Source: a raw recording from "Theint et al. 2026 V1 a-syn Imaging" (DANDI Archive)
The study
Lewy body dementias involve alpha-synuclein aggregates in cortical neurons. The authors injected primary visual cortex (V1) of Thy1-jRGECO1a mice with alpha-synuclein pre-formed fibrils, which seed aggregates, or a control solution, and imaged the mice awake over the following months.

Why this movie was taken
It is one of many recordings of spontaneous and visually evoked activity, not chosen for what it shows. Mouse 306, head-fixed, 2 months after injection; fibrils or control is not stated. Upper layers of V1, through a cranial window. The red calcium indicator jRGECO1a brightens when neurons and their processes fire; it does not show aggregates. Left: fluorescence. Right: same field, dF/F above each pixel's 30th percentile, 0% black to +86% white; faint flickering grain is photon noise. By protocol, gratings in one of 8 directions drift for 1 s, then 3 s of gray; onsets and directions are not in the file. Excerpt of raw frames 357-956 of 1500 (10 Hz), 4 averaged per frame: 150 frames, 0.4 s apart, 0-59.6 s. Pixels 1.1 µm (whether before or after the 75% resize is unclear). Rigidly aligned, smoothed; motion in depth remains; bleaching uncorrected; may be rotated or mirrored.

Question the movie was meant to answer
How active are V1 neurons while the mouse views gratings, and does alpha-synuclein pathology affect this?

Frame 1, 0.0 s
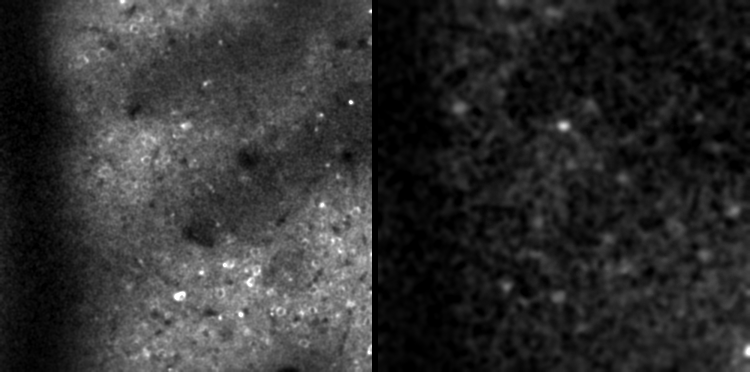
The tissue is a sheet of upper-layer V1 in an awake mouse, where Thy1 drives jRGECO1a mainly in excitatory pyramidal neurons. Many somata appear as rings because a nuclear export signal keeps the indicator in the cytoplasm. A few sources are filled and bright; high calcium, strong expression or indicator stored in lysosomes could each explain that, whereas nuclear filling was not seen in these lines (PMC6181368). The haze between cells is neuropil, the unresolved mesh of dendrites and axons. The broad dim bands and dark round patches are probably blood vessels and the shadows they cast, so few cells are visible there.

When a neuron spikes, calcium enters through voltage-gated channels and binds jRGECO1a. In Thy1-jRGECO1a mice the signal halves in only about 110-180 ms (PMC6181368), so a burst should fade within one or two frames. In mouse V1, many neurons prefer particular grating directions, so each grating should recruit a different sparse subset. The experiment asks whether seeded alpha-synuclein changes this activity. The aggregates are not visible here, and this mouse's treatment is unknown.

At this moment few neurons are strongly active. One compact soma above the centre, matching a bright cell in the fluorescence, and another at the lower right edge are clearly above baseline, and several others are weakly raised. The neuropil is moderately raised across the field. Whether a grating is on cannot be told.

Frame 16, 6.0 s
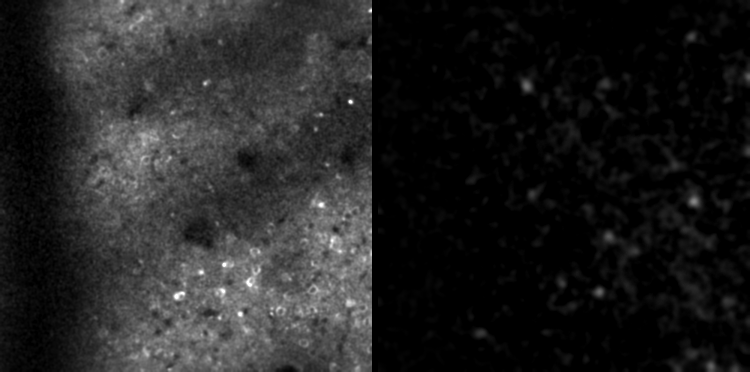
Different small groups of neurons fire in brief turns, with no event recruiting the whole field. The strongest is a soma near the dim left margin: near baseline at 0.0 s, it saturates the dF/F scale from 0.4 to 1.2 s, with several weaker cells across the field, is down by about half at 1.6 s and is near baseline by 2.0 s. That fits about a second of spiking followed by calcium clearance and indicator unbinding. Other cells peak around 4.0 s and yet others at 4.8 s. At 5.2 s a further set fires, including the same left-margin soma again, so the active groups turn over but can share members. Direction-tuned responses or spontaneous firing could both explain it.

The neuropil is raised at 0-0.8 s, low at 2.0 s, raised from 4.0 s to a maximum at 5.2 s, and low again now, when only a few cells are weakly raised. This could be shared synaptic input rising and ebbing with the 4 s stimulus cycle, or with arousal. Small static landmarks keep their contrast as the background swings, so a change in illumination is not the cause.

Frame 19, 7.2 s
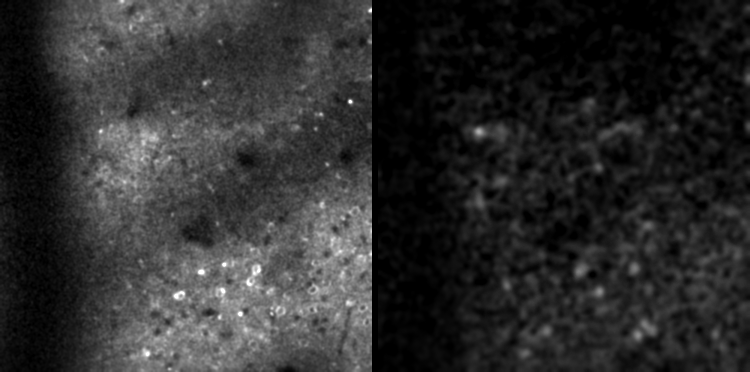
The neuropil switches from quiet to broadly raised in one 0.4 s step. The diffuse signal sinks to a low at 6.8 s, then rises at 7.2 s across most of the field, about twice as strongly in the lower half as in the upper. Shared synaptic input driving many dendrites and axons at once could do this, perhaps at a change in the visual stimulus or in arousal. The focal plane appears steady across the step: the rings and a thin dark line near the lower right, probably a capillary, are present before and after it.

Individual neurons do not simply follow this background. One ring-shaped soma in the upper left is weakly raised at 6.4-6.8 s, while the neuropil is low, and is no longer distinct at 7.2 s. A different cell in the left bright patch and several in the lower tissue now stand out. One lower soma, raised at 6.0 s and then faint, is raised again, which suggests renewed firing.

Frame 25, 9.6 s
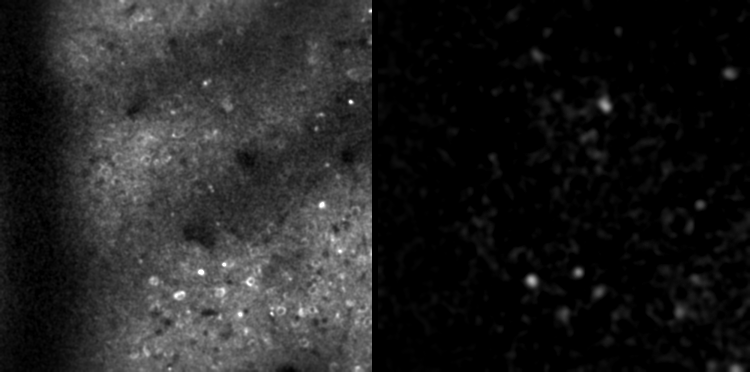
A burst of network activity recruits many neurons within about a second, then ebbs. The neuropil is lower at 7.6 s, rises broadly at 8.0 s with two neighbouring somata at the upper right, and stays raised through 8.8 s. A top-edge soma and a filled lower soma join abruptly at 8.4 s and saturate, and another at the upper edge of the left bright patch peaks at 8.8 s. Most fade by 9.2 s, as expected when firing falls and calcium clears, although a few cells in the lower and right tissue peak only then.

Raised periods near 0-0.8, 4.0-5.2 and now 8.0-8.8 s fit the 4 s grating cycle, so a visual response is plausible, though arousal could contribute and onset times are unknown. The 7.2 s rise had fallen by about half by 7.6 s, so it was a brief fluctuation ahead of this burst.

By 9.6 s the neuropil is very low. The filled lower soma is still moderately raised, its ring-shaped neighbour is fading from a peak at 9.2 s, and an upper soma stands out. These are late firers in an otherwise quiet network, and the fixed landmarks show that the plane has not moved.

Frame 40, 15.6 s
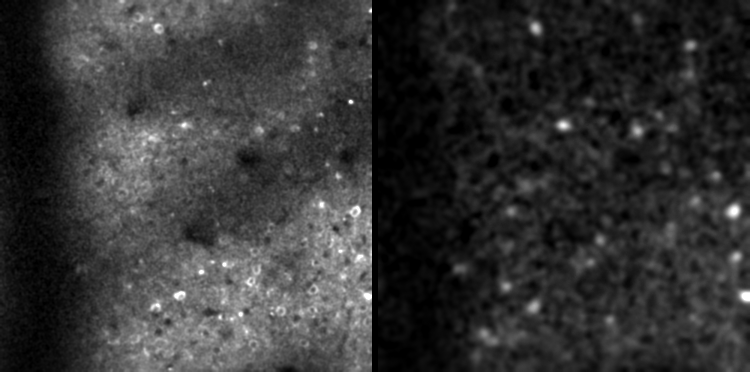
The V1 network moves from a lull into another broad recruitment, about as large as the one at 8.4-8.8 s. The two lower somata lit at 9.6 s fade by 10.4 s, which fits calcium clearance; an inactive jRGECO1a neuron is dim, so the ring-shaped one also becomes hard to see. One lower soma stands out at 11.6 s. At 12.8 s the neuropil is raised with few strong somata, which could reflect shared input that leaves most cells below spike threshold, and at 13.6-14.0 s it is nearly silent.

The neuropil is raised again at 14.4 s, when a lower soma brightens. It then climbs to a strong level at 15.6 s, most in the lower tissue. A scattered group of more than twenty cells is active by then, and two at the right margin saturate the scale. Such large, cell-specific rises suggest spike bursts.

The 12.8 and 15.6 s rises fit the 4 s cycle roughly, but the brief one at 14.4 s does not, so spontaneous activity or arousal must also contribute.

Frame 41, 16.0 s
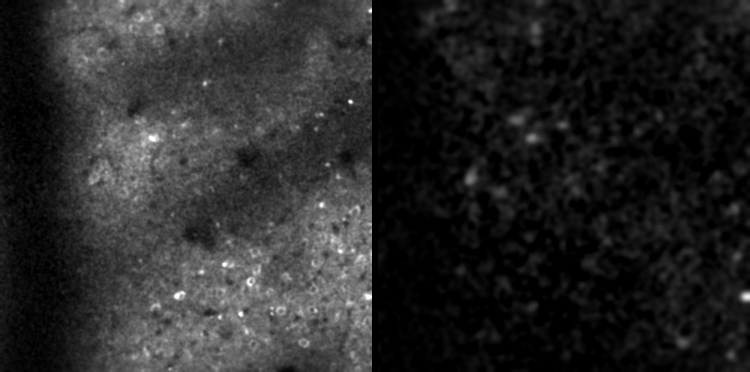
The scattered group that dominated at 15.6 s goes almost silent within 0.4 s. The ring-shaped soma near the right margin, saturated a moment ago, is close to baseline, and most lower and central cells that lit with it have faded. Such a drop is fast but compatible with the indicator: in Thy1-jRGECO1a mice the signal halves in about 110-180 ms (PMC6181368), so 0.4 s spans two or three half-decays. The group therefore probably stopped spiking together. Landmarks near these cells are unchanged, and the dimming of somata in raw fluorescence is what falling calcium itself would produce.

The cell cut by the right edge stays very bright, suggesting continued firing. A few somata in the left bright patch, including a pair of rings, are modestly raised, so a different set may be starting to fire.

The neuropil falls from strongly raised to modest, by almost fourfold in the lower tissue but by less than half in the upper tissue. Shared input has thus ebbed unevenly.

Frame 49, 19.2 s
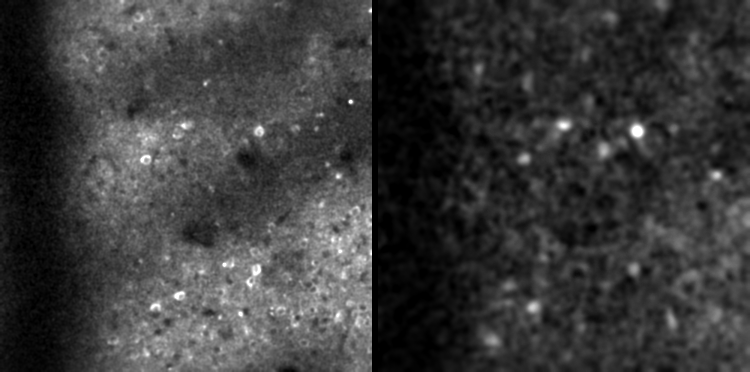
Two different groups of V1 neurons fire about 3 s apart, with the neuropil fluctuating between them. The left-patch cells that were only modestly raised at 16.0 s reach strong peaks at 16.4-16.8 s, along with a lower soma, so the 16.0 s rise was probably the start of this burst. The lower soma is still moderately raised at 17.2 s and indistinct by 17.6 s, a fade that fits calcium clearance after a spike burst.

The neuropil is almost silent at 17.2 s, raised at 17.6 s and silent again at 18.0 s. These swings are fast, but each step spans two or three indicator half-decays, so brief volleys of shared input can explain them. It then builds through 18.8 s to its highest level so far at 19.2 s, when a ring-shaped soma just above the central dark patch saturates and others join, several of which were too dim to see while inactive.

The two events differ in place: the 16.4 s burst is mainly in the left tissue, whereas the neuropil at 19.2 s is strongest in the lower tissue. The lower-tissue rises at 15.6 and 19.2 s are 3.6 s apart, close to the stimulus period.

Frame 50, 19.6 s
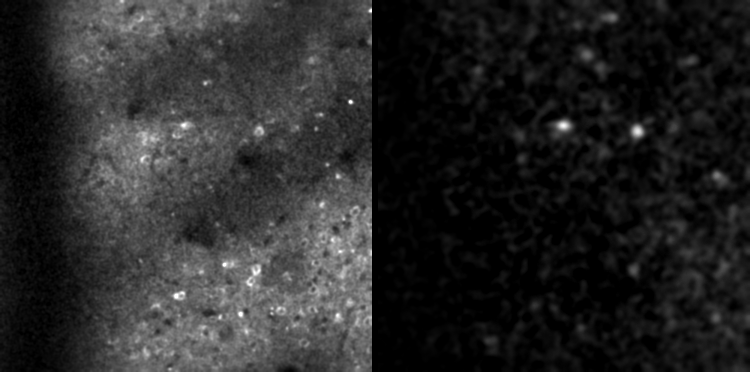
The V1 network drops from a broad rise to a low level in one 0.4 s step, while two neurons stay clearly active. The neuropil falls about threefold, leaving a faint remnant toward the lower right. A step of two or three jRGECO1a half-decays allows this if shared input and spiking simply stop.

Individual cells support that. A ring-shaped soma in the left bright patch and a lower-left soma, both raised at 19.2 s, are now near baseline and fainter in raw fluorescence, as expected when calcium falls in a dim-at-rest indicator. The ring beside the central dark patch dims from saturation but stays strong, so it probably spiked later or for longer. A bright soma at the upper edge of the left patch hardly fades, suggesting continued firing. Neighbouring rings and dark vessel profiles look the same in both frames, so a shift in focus is not needed.

The recruitment at 19.2 s was therefore brief, and its cells stopped at different times.

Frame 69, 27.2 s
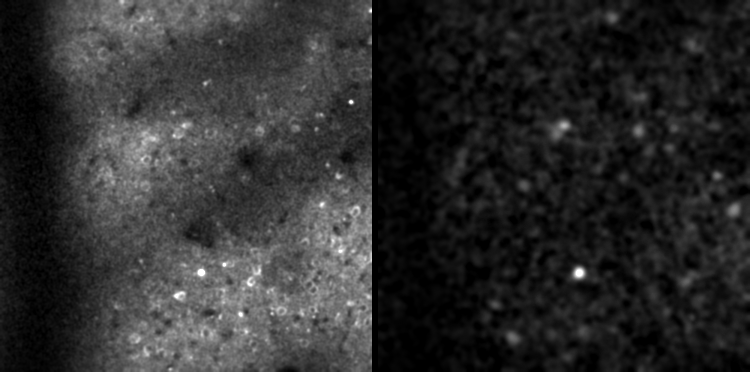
V1 keeps rotating activity through different neurons, but one cell returns repeatedly. At 20.8 s the upper tissue is most active: a soma near its dim left margin comes close to saturation and several others rise, including a top-edge cell and an upper-right cell that also fired at 8.4-8.8 s, while most of the lower tissue stays low. A round lower soma is also raised. It is near baseline by 22.0 s, saturated at 23.6-24.0 s, still strong at 24.8 s, near baseline at 26.0 s and saturated now. It stays visible throughout, so repeated spiking with calcium clearance between bouts explains it well.

At 24.8 s the neuropil is broadly raised, with left-patch cells and several lower somata active. It is almost silent at 22.0 and 26.0 s, raised between these lows, and moderately raised now.

The groups at 20.8 and 24.8 s fit the 4 s grating cycle, and their partly different members could reflect direction tuning. The round soma's peaks at 23.6-24.0 and 27.2 s come about a second ahead of that phase, so it may also respond to another part of the stimulus cycle or fire spontaneously. The ring by the central dark patch and cells at the left patch's upper edge are again modestly raised.

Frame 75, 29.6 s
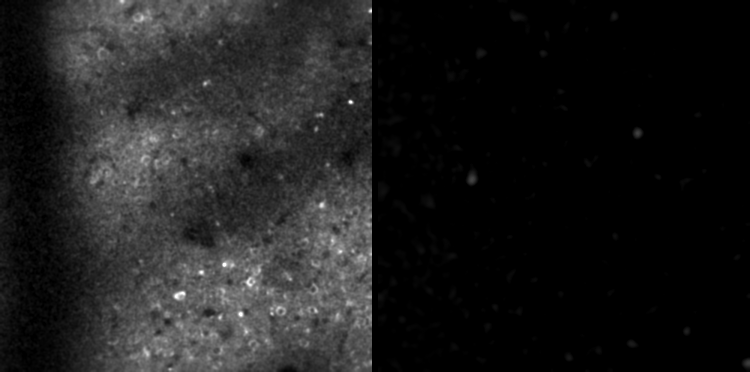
V1 activity passes through two successive groups of neurons. At 27.6 s the neuropil rises strongly and two somata near the right margin brighten, one nearly to saturation, with several others; both are near baseline by 28.0 s. That is as fast as jRGECO1a allows in these mice, so a short burst that ended within the frame explains it. Two top-edge neurons then brighten from 28.4 s, saturate at 28.8 s and fade at 29.2 s, a graded course that favours spiking followed by calcium clearance. Their peak fits the 4 s cycle after 20.8 and 24.8 s, with the neuropil raised mainly in the upper and left tissue.

The round lower neuron dims by 28.0 s, rises again at 28.4-28.8 s and is indistinct by 29.6 s. By then signal has fallen almost everywhere to below the usual baseline, leaving two weakly raised somata. Rings, dark nuclei and vessel profiles are as sharp as before, so this is probably a real field-wide drop in neuropil calcium, when shared input to the sheet briefly falls below its usual level.

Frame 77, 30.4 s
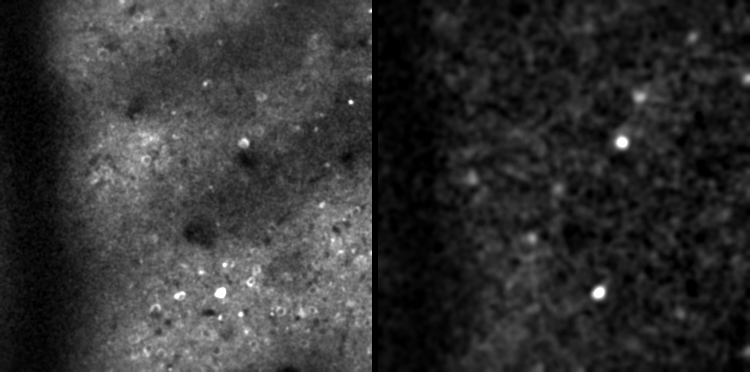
Two neurons become strongly active as the wider V1 signal recovers from its lull. A lower soma, inconspicuous at 29.6 s, brightens at 30.0 s while the neuropil is still near its low, then saturates at 30.4 s. That isolated build-up over two steps favours spiking with calcium accumulating in one cell, and shows that a neuron can fire without a visible neuropil rise.

A soma at the upper edge of the central dark patch goes from indistinct to saturated between 30.0 and 30.4 s. It lies close to the ring that saturated at 19.2 s but is a different cell. Nearby rings and the dark patches look the same before and after, so a burst is the best explanation.

The neuropil returns to a clearly raised level across the whole field in the same step, about evenly in upper and lower tissue. The timing falls midway between the peaks of the 4 s cycle, so spontaneous firing or a change in arousal is more likely than a grating response.

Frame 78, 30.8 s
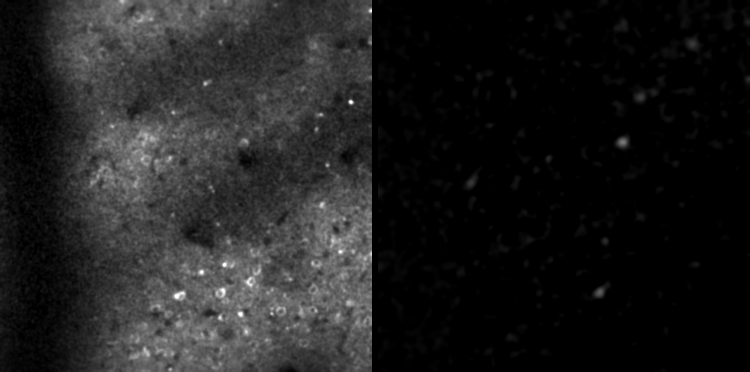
The two neurons that saturated at 30.4 s are already dimming, as expected if their spike bursts have ended and calcium is clearing. Both fall from saturation to moderate dF/F in 0.4 s, in line with an indicator that halves within about 0.11-0.18 s in these mice (PMC6181368). In raw fluorescence the lower one changes from a filled disc to a ring, and the one beside the central dark patch becomes a faint ring. During the burst the bright cytoplasm above and below, blurred by the optics, probably hid the darker nucleus, which shows again as calcium falls.

Other rings, spots and vessel profiles in the lower tissue hold their places, so the plane has not shifted. The neuropil nevertheless falls to baseline or below, much as at 29.6 s, so the return at 30.4 s was a brief volley inside a longer quiet spell. The residual signal in both somata, and weakly in two upper cells, fits calcium outlasting the spikes.

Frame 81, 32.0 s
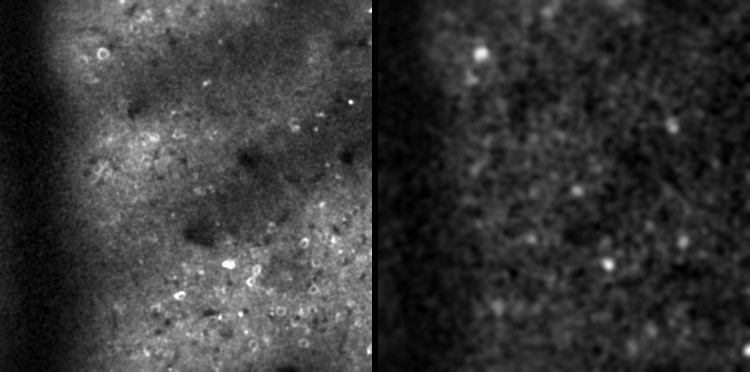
V1 comes out of the lull and recruits a new, scattered set of neurons, mostly in the last 0.4 s. The neuropil recovers partly at 31.2 s, dips at 31.6 s, then rises strongly and evenly across the field at 32.0 s. This fits the 4 s grating cycle, so a visual response is plausible.

The best evidence for spiking is a ring-shaped soma in the upper left. It is near baseline at 31.2 s, weakly raised at 31.6 s and close to saturation at 32.0 s, which suggests calcium building up during a burst. A soma in the upper right half is already raised at 31.2 s and strengthens. A lower soma jumps to a bright, filled disc only at 32.0 s; its surroundings are unchanged, so it probably began to fire within this frame. A soma cut by the lower right edge also becomes bright.

The two neurons still dimming at 30.8 s are weak or indistinct by 31.2 s, the expected end of clearance three to seven half-decays after their peak.

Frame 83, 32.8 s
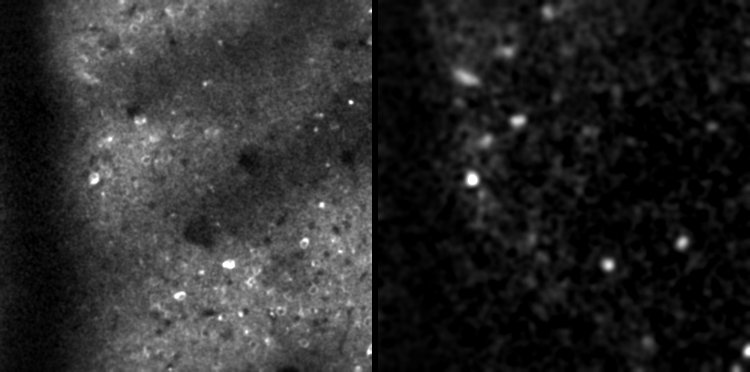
Activity in V1 passes to a new group of neurons concentrated in the left tissue, while the field-wide rise of 32.0 s falls away in steps. A soma at the left margin goes from indistinct to saturated at 32.4 s and stays saturated. Two others nearby, one elongated and one at the upper edge of the left patch, strengthen over both steps, as calcium builds up during spiking.

The group is not new to the movie. The left-margin soma and the cell at the lower right edge also led the activity at 0.4-0.8 s, one full round of eight 4 s presentations earlier. Return after 32 s is what a fixed sequence of eight grating directions would produce, so these are probably direction-tuned responses.

A lower-right soma active since 32.0 s is strongest now, and the filled lower soma fades only slightly, which suggests continued spiking. The upper-left ring falls from near saturation to about half at 32.4 s and is near baseline at 32.8 s, a graded clearance. The neuropil falls more slowly in the upper tissue than in the lower.

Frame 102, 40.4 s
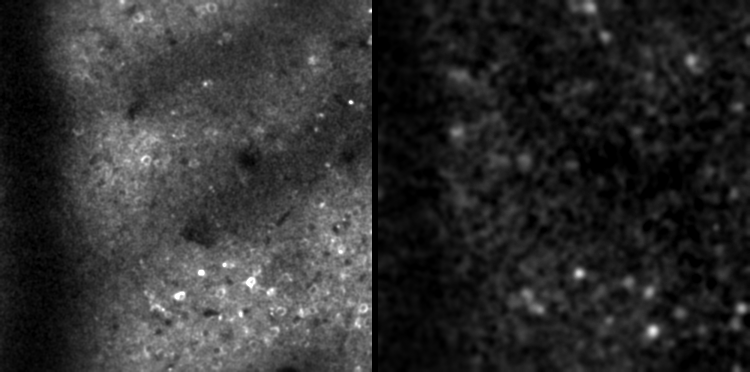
V1 activity turns over from the left-tissue group through lulls to a looser group in the lower tissue. The left-margin soma is still saturated at 33.2 s, about half down at 33.6 s and weak at 34.0 s, a fade that fits calcium clearance. A lower-left soma saturates at 34.8-35.2 s and then declines in steps through 35.6 and 36.0 s, so it fired a burst lasting about a second. Around it, more than twenty cells are active at 35.6 s, mostly in the lower tissue. A top-edge neuron peaks at 36.8 s, as it did at 4.8 s, exactly 32 s earlier.

The network is quietest at 38.4 s. The neuropil is broadly raised at 39.2 s and again at 40.0 s, when the ring above the central dark patch saturates, and stays moderately raised at 40.4 s. By then several different lower somata are active.

This timing follows the 4 s cycle: upper cells around 32.8 and 36.8 s, lower-tissue rises around 35.2-35.6 and 39.2-40.0 s. A thin dark line in the lower right, probably a capillary, is present through lulls and rises alike, so depth changes do not drive the background.

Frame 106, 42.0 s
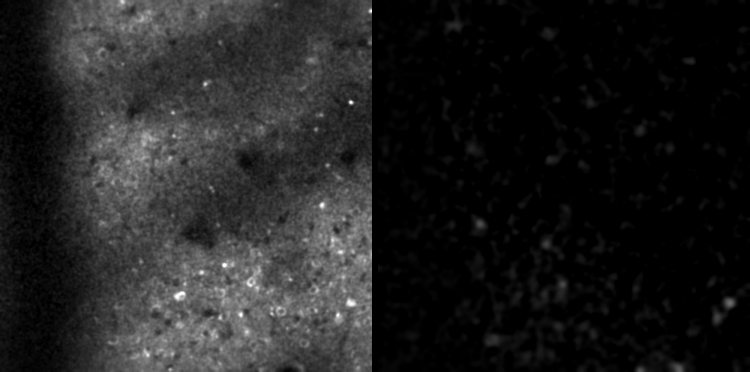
V1 neurons repeat a pattern seen 32 s earlier before the field-wide signal sinks again. At 40.8 s a round lower soma and a top-left neuron saturate and an upper-right soma nearly does. These are the same three cells that led the burst at 8.4-8.8 s, joined by some of the same weaker ones. Eight 4 s presentations separate the two events, so the repeat is best explained by one grating direction returning to neurons tuned to it.

The round soma, already raised at 40.4 s, is moderate at 41.2 s and indistinct by 41.6 s. The top-left neuron goes from a ring to a filled, saturated disc and back to a ring across 40.4-41.2 s. Both courses suit brief spiking followed by calcium clearance. A soma below the left patch is strong only at 41.6 s, off the cycle, so it may have fired spontaneously.

The neuropil peaks just before the cells, at 40.0 s, dips at 40.8 s, rises again at 41.2 s and is near its low by 42.0 s. Shared input therefore does not rise and fall in step with these somatic responses. Rings and vessel profiles are unchanged at 42.0 s, so this lull is probably neural.

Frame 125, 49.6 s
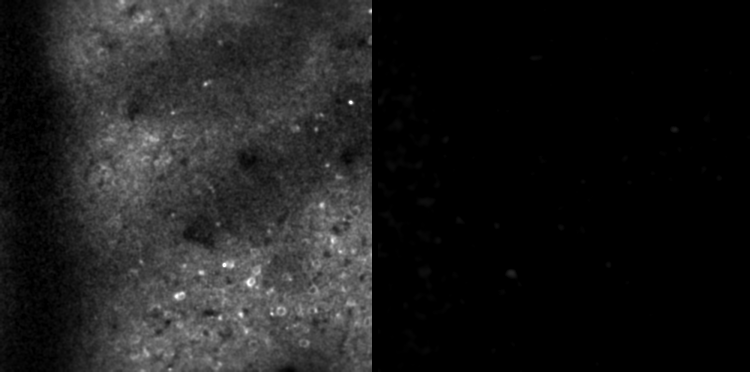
V1 passes activity through three mostly different groups of neurons between two deep lulls. At 43.2 s an upper-left soma is raised while almost everything else is silent, which favours firing of that one cell. At 44.4 s two top-edge neurons approach saturation or reach it, the pair from 28.8 s, again with neuropil raised mainly in the upper and left tissue. Their return 16 s later is half a round of eight directions. If directions advance in equal steps, that is the same orientation drifting the opposite way, to which orientation-tuned neurons would also respond.

Recruitment is broad at 46.8-47.6 s, in the lower tissue and at the right margin, a phase of the 4 s cycle at which lower-tissue rises also came at 15.6, 19.2 and 35.2 s. By 48.4 s the left-margin soma and others replace it. One lower soma, visible throughout, brightens strongly at 48.4-48.8 s and has dimmed by 49.6 s, supporting a burst followed by clearance. The left-margin soma and this lower soma also fired together at 16.4 s, 32 s before.

At 49.6 s only one weak soma remains and the neuropil is at its lowest yet. Slow dimming of the recording adds a little, but the landmarks are steady, so the network is probably truly quiet.

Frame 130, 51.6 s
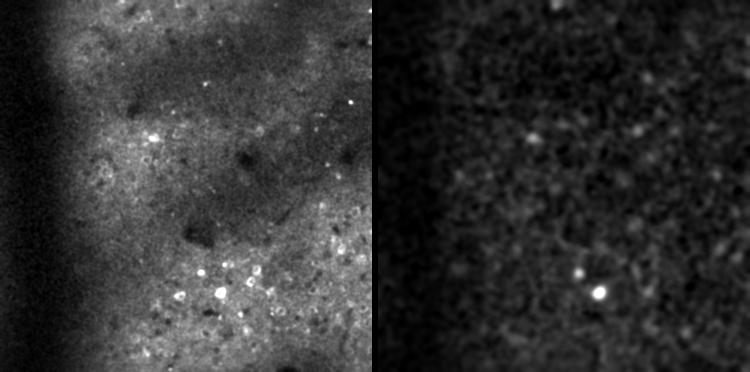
V1 climbs out of the lull through a sequence of single-cell events, ending with a broad rise at 51.6 s. First, a lower neuron brightens at 50.0 s and more strongly at 50.4 s, changing from a ring to a filled disc while the neuropil stays almost silent. It is a clear ring before and after, so a spike burst in one cell explains this. Its return to near baseline by 50.8 s is within the indicator's fast decay.

At 50.8 s two upper somata are active as weak neuropil signal returns, mainly in the upper and left tissue; both have faded by 51.2 s. A different lower neuron, the one that fired at 30.4 s, is raised at 51.2 s and a saturated disc at 51.6 s, joined by the round neighbour and a left-patch soma. Its two-step rise suggests calcium accumulating during spiking.

The neuropil builds over three steps, suggesting growing shared input or arousal, and ends strongest in the lower tissue. That is the same phase of the 4 s cycle as the lower-tissue rises at 15.6, 35.6 and 47.6 s.

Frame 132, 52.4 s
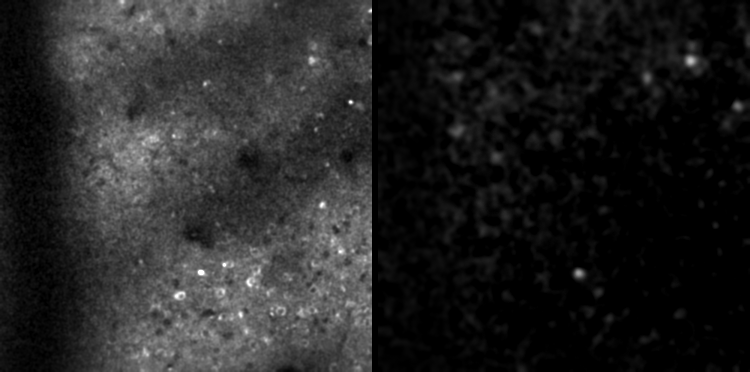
The burst in the lower tissue ends, and one neuron clears its calcium in steps while its neighbour stays active. The neuron saturated at 51.6 s falls to moderately high dF/F at 52.0 s and is barely raised now, turning from a filled disc into a faint ring. This supports spiking followed by clearance. The neighbour declines only slowly, suggesting continued spikes.

The neuropil weakens at 52.0 s, then nearly vanishes from the lower and right tissue, leaving a remnant in the upper and left. The thin dark line is still there, so the plane has held, and the uneven loss probably reflects input ebbing first from the lower tissue.

An upper-right soma brightens strongly as others fade, with weaker cells at the upper right edge. The same cells fired together at 20.4-20.8 s, 32 s earlier, along with the round lower neuron that is active again now. Return after eight presentations makes firing evoked by the same grating direction the best explanation, with the soma's new visibility in raw fluorescence simply showing its high calcium.

